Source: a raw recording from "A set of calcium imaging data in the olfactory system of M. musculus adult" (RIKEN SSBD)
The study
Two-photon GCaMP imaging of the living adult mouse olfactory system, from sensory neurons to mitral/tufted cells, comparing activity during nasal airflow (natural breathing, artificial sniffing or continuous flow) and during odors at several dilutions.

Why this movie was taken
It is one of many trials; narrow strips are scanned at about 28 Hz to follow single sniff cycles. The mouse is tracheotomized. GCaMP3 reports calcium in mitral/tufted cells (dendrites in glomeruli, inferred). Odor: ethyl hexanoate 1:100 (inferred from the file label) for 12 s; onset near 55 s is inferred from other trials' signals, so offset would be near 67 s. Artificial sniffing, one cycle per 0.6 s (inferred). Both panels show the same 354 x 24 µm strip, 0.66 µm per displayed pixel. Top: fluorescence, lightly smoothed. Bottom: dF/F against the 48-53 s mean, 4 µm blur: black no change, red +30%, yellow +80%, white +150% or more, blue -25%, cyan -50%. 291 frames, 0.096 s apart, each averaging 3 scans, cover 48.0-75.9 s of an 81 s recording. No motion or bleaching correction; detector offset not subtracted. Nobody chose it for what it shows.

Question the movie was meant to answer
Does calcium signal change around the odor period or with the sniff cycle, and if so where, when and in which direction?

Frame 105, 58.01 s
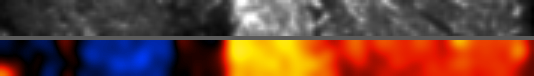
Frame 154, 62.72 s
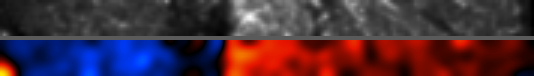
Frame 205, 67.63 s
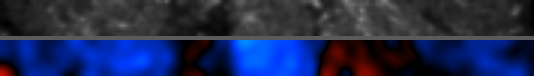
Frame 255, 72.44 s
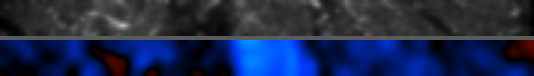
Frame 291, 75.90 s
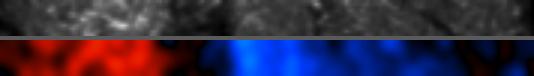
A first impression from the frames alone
First and brief: strong burst, collapse under odor, long low calcium, then a late rise more than 6 s after odor. Seen in frames: these tufts respond first (54.83 s), peak near +110% at 55.4 s, return to baseline by about 57 s, stay 10-20% low for about 15 s, cross baseline near 73.5 s and reach about +20-33%. The region that responds earliest is also the first to stop. The notes report the same sequence in three other trials with this odor. Inference: a high-affinity input may enter depolarization block or adapt, or the burst may recruit lasting inhibition. The late rise could be rebound, sensory recovery, or odor falling back into the receptor's working range as residue clears. The last would predict a second response as concentration drops.

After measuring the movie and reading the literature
Most prompt glomerulus falls silent, then wakes late
In 4 of 4 repeats of one strong odor in one imaged strip, the patch of smell-relay dendrites that answered first went quiet within 2 to 3 seconds, stayed below its resting level until about 5 seconds after the odor ended, and then rose above rest, with the same part of the patch waking first each time.

The cause is untested: no lower dilution, sensory-axon recording, odor trace or odor-free trial was available. What follows is one patch of dendrites in one mouse, seen in 4 of 4 trials.

The first reader's sequence is real. The left patch answers ethyl hexanoate first, one displayed frame (0.1 s) ahead of the paced glomerulus and 0.2-0.34 s ahead of the right regions. It peaks at +159 to +185%, recrosses baseline within 2-3 s, stays 11-30% below rest, and rises to +15 to +38% beginning about 5 s after odor end. The rise shrinks from trial to trial.

Could processing have made it? Percentages depend on the baseline window, display scaling and undetermined detector offset, and three-scan averaging limits the 0.1 s lead. A strip cannot show structures above or below. None of these reverses the sign of a signal in one region while its neighbors stay low. The excerpt stops at 75.9 s, so the peak and end of the rise are unseen.

The low phase has structure. Sniff modulation halves early in the odor, regrows about threefold while the neighbor's stays constant, drops to noise level when odor ends, and returns with the late rise. One decaying inhibition does not give that order. Neighbor-driven inhibition fits poorly because the low phase outlasts neighbor activity. The simplest reading is rapid silencing or adaptation of strong sensory input, then recovery. The nearest opened paper, PMC8059884, reports strongly adapting input at high concentration, so burst and collapse are a new case of a known kind.

The late rise is less settled. Its sniff phase is 0.13-0.20 cycle later than before odor and within 0.06 cycle of the late-odor phase in 4 of 4 trials, favoring residual odor. Against this, the paced neighbor also shifted later in 3 of 4 trials by 0.05-0.09 cycle, short windows scatter, and the response waited 5 s.

What was not found in the papers read is a fixed order of waking. Pixels selected from the other three trials led mid-ranked pixels in the left-out trial, 4 of 4: by 1.8-2.4 s at baseline crossing, 1.05-1.7 s at half their own rise and 0.4-0.6 s at first departure, with similar bursts. Late-odor sniff maps predicted early-rise maps (partial r 0.71-0.80); pre-odor sniff maps did not (-0.09 to 0.14). Null difference maps scattered from -0.48 to 0.47. A curved process is visible leading in single frames. Whether these are sister cells with different readiness or two intermingled glomeruli is unknown.

Deciding tests: the same field at lower dilutions, and sensory axons in the same glomerulus.

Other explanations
1. Depolarization block of the imaged cells themselves: about 7%. Against: calcium is below rest, whereas blocked depolarized dendrites would be expected to hold raised calcium (inference). Block in sensory neurons remains possible within the best explanation.

2. Lateral inhibition from active neighbors as main cause: about 10%. For: neighbors are active during L's odor-period low. Against, 4 of 4: L stays at its lowest for about 5 s after M and the right regions fall to or below baseline, and L's sniff responses regrow while M's are undiminished.

3. Long inhibition or after-hyperpolarization following L's own burst: about 20%. For: M also drops to -0.17 to -0.40 after its response, and process-by-process differences in recovery fit a local cause. Against: sniff responses regrow during odor and vanish at odor end, so one decaying inhibition is not enough.

4. Focus shift, drift, bleaching or bleed-through: about 3%. Against: the right-hand pattern is kept, the map result survives shift and blur terms and appears in drift-insensitive sniff maps, M's modulation was constant while L's rose about threefold. For: L has a small apparent shift late.

5. Airflow or state change near 72 s: unlikely; M and the right regions stay below baseline. No airflow record, so untested.

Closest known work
Nearest opened: PMC8059884. Glutamate onto mitral/tufted dendrites becomes highly adapting at high concentration; in its awake example the most sensitive glomerulus adapts more; biphasic excitation-suppression in 3.5% of pairs; sniff coherence falls with concentration. Same: brief burst, low phase, reduced sniff-locking. Left as new: sniff-locked recovery within a 12 s odor, renewed silence at odor end, a rise above rest about 5 s later, and a fixed spatial order of waking. Its odor lasts 2-4 s and I read passages, not all of it.

Lecoq et al. 2009 (PMC6666444): not open; peripheral adaptation at high concentration, known here through citing papers.

PMC4585128 (passages): 30 s odor depresses later responses for minutes, attributed to sensory neurons; no late rise in passages read.

PMC3578271 (passages): OFF responses at odor end in 2% of glomeruli; prompt and without 5 s of silence as described.

PMC5890244 (passages): sister cells of one glomerulus differ, first sniff only.

PMC9352350, PMC7335155, PMC5517565: opened; no equivalent in passages read.

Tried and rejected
Focus or drift: rejected after adding shift and blur terms, though L's small late shift remains unexplained. Bleed from M: rejected. Lateral inhibition as sole cause: low phase outlasts neighbor activity. Locking of the late rise by trial 14's delay: inconclusive. A 2 s lead of the first-waking pixels: reduced to 1.05-1.7 s once rise size is accounted for. My earlier statement that M returned to its pre-odor phase: wrong, it stayed shifted in 3 of 4 trials. Null difference maps: individual values reach -0.48 and 0.47, so a single map correlation is not proof. Not available: lower dilutions, sensory axons, odor measurement, 76-81 s.

